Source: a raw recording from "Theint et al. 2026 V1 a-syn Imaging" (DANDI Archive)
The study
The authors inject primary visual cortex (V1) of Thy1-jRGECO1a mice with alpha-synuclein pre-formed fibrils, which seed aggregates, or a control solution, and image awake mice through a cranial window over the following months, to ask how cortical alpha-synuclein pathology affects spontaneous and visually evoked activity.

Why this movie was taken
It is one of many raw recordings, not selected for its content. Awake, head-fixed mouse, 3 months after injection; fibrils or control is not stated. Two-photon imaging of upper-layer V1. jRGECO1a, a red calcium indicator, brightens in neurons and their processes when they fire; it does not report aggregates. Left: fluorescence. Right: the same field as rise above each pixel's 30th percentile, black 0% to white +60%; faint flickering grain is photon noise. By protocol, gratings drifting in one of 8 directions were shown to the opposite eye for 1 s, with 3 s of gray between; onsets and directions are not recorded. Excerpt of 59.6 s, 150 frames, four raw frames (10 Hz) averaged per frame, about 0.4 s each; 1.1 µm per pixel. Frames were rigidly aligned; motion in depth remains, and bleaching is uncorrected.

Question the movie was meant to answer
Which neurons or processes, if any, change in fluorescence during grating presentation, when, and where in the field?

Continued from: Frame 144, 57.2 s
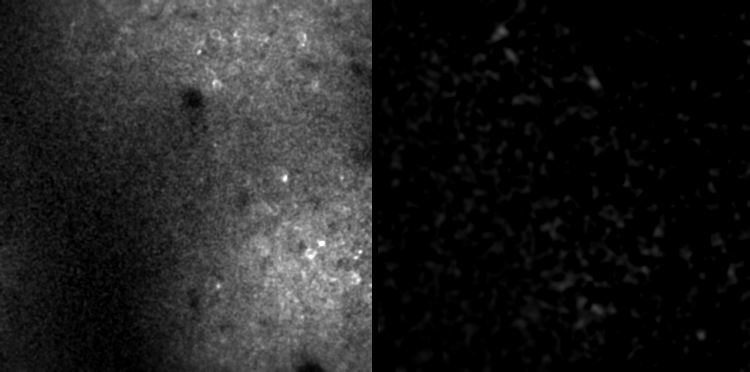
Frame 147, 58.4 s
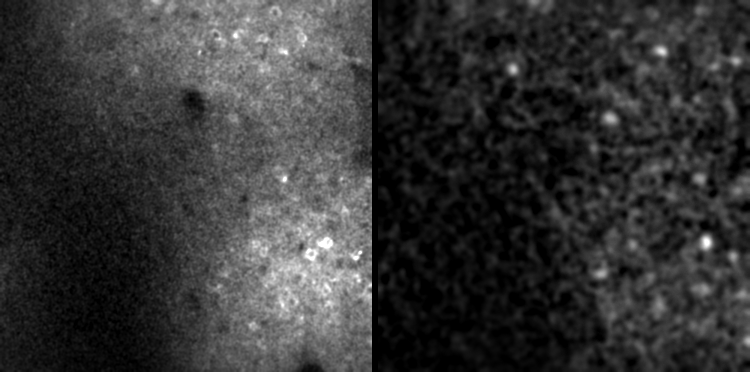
Diffuse neuropil signal returns across the well-labelled tissue at 57.6 s and grows through 58.4 s, probably as shared input reaches many dendrites and axons, while a few neurons become active in turn. A soma near the presumed vessel brightens strongly at 58.0 s and is dimmer in the same place at 58.4 s, as expected of a short spike burst followed by calcium clearance, although it was indistinct before. By 58.4 s a soma in the denser group is strongest; its ring was already in focus at 57.6 s with little rise and now looks filled, so firing is the better explanation.

Sites beyond the vessel are less certain. Several appear at different places in successive frames, as brief firing in different cells or small movement would produce; most steady cells keep their form.

This wave begins 3.6 s after the one at 54.0 s, near the stimulus cycle, and like it falls between the main 4 s peaks. It could be a later phase of the response to each grating, or spontaneous activity.

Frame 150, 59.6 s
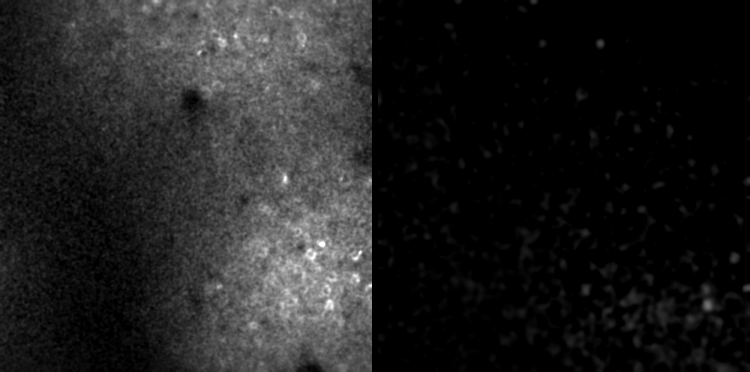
The last broad wave fades and the cortex falls nearly silent as a few neurons finish their bursts. The denser-group soma strongest at 58.4 s is still raised at 58.8 s, weak at 59.2 s and at baseline by 59.6 s, a graded decline in one place that fits calcium clearance after spiking stops. A cell at the field's edge beyond the vessel is strongly active at 58.8-59.2 s, and at 59.2 s the ring-shaped soma near the vessel, active before at 2.0-4.0, 22.4 and 30.4-31.2 s, fires once more.

Neuropil wanes stepwise and reaches its low level by 59.6 s, probably as shared input subsides. The steady cells stay sharp, so movement in depth is not needed to explain the fall.

Over the minute, small, changing sets of neurons fire on a neuropil that does carry a 4 s rhythm: in 14 of 15 successive 4 s cycles it is higher in the first half-second than about 1.2-2.0 s in, with the movie's start as zero. A few neurons repeat at fixed points in that cycle, while many rises fall elsewhere. Grating-driven activity is therefore likely but rides on spontaneous activity; unrecorded onsets prevent assigning directions, and nothing here indicates fibril or control treatment.

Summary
In upper-layer V1, spiking opens calcium channels in pyramidal neurons, and jRGECO1a brightens as calcium enters, then dims as it is cleared, halving in under 0.2 s in this kind of mouse (PMC6181368). Here, small, changing sets of neurons fired in short bouts, within a neuropil of dendrites and axons that rose and fell together. Neurons near the presumed vessel led at 0.8-1.2 s and the denser group followed at 1.6-2.4 s. Broad neuropil peaks came near 4.4, 8.4, 12.0, 16.4, 24.0, 28.4, 36.4, 40.4, 44.4, 48.4 and 52.4 s, with others between them, including 2.4, 18.8, 22.4, 26.4, 55.6 and 58.4 s. Near-silent lulls separated many, as at 17.6-18.4, 22.0 and 28.8 s. The best-supported bursts were in somata that stayed in place: a pair near the vessel at 0.8-2.0 and 16.4-16.8 s, a denser-group pair at 23.6 s, a soma beyond the vessel at 52.4-53.2 s, and denser-group somata at 55.2-56.0 and 58.4-59.2 s. Movement clearly distorted the tissue only at about 38.4-41 s; elsewhere steady cells kept their form, although shifts of a few micrometres could pass unnoticed.

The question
Largely. Neurons and neuropil change in step with the 4 s stimulus cycle, although the gratings' onsets and directions are unknown. Counting from the movie's start, neuropil is highest in the first half-second of each 4 s cycle and lowest 1.2-1.6 s in, by about 8 percentage points on average, and 14 of 15 cycles follow this pattern; shuffling times within cycles almost never reproduces it (p = 0.0002). One soma near the vessel fired at 0.8-1.6, 12.8-13.2, 16.8-17.2, 25.2 and 32.8-33.6 s, always about 1 s into the cycle, with one further bout off this timing at 34.8 s during movement; its neighbour fired at 1.2-2.0 and 16.4-16.8 s. A soma beyond the vessel fired at 20.4, 44.0 and 52.4 s. Others recur about 2-3 s in, such as a ring near the vessel (2.4, 22.4, 30.8 s) and a denser-group soma (6.4, 26.4, 42.0, 54.0 s). Overall 14 of 58 active sites kept such timing, against 0 of 78 when the same mouse faced a black screen at 2 months, and 0 of 22 in another mouse. Grating drive is therefore likely, with responding in only some cycles as direction preference predicts, but arousal or movement triggered by the gratings cannot be excluded. Much firing fits no rhythm and is probably spontaneous. Onsets and directions are still needed to assign responses. Treatment effects cannot be judged.

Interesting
1. Locked activity comes at two points of the cycle about 2 s apart: neuropil and some somata early, other somata later, with a smaller second neuropil rise. One could be the response to a grating and the other to its end, or cells may differ in latency. I am fairly confident of the two timings but unsure of their cause. Aligning traces to recorded onsets, and varying grating duration, would separate these.

2. Some neurons fire strongly while neuropil is quiet (34.0, 46.4 s), whereas neuropil also rises with few active somata (11.6, 44.4 s). Individual neurons may differ in their coupling to the local population. In other V1 work, neuropil responds to gratings more reliably than neighbouring somata (PMC5519560), which agrees with the steadier rhythm here. My confidence is moderate. Correlating each soma with surrounding neuropil over a longer recording would test this.

3. A compact, very bright spot in mid-field persists through lulls and does not follow either the neuropil or the 4 s cycle. It could be sensor accumulated in lysosomes, which jRGECO1a does in V1 neurons (PMC4846379), including in Thy1-jRGECO1a mice (PMC6181368), or a small silent cell part. My confidence in the lysosomal reading is moderate. LAMP1 staining in the same tissue would test it, and counts in fibril and control mice would show whether pathology alters them.

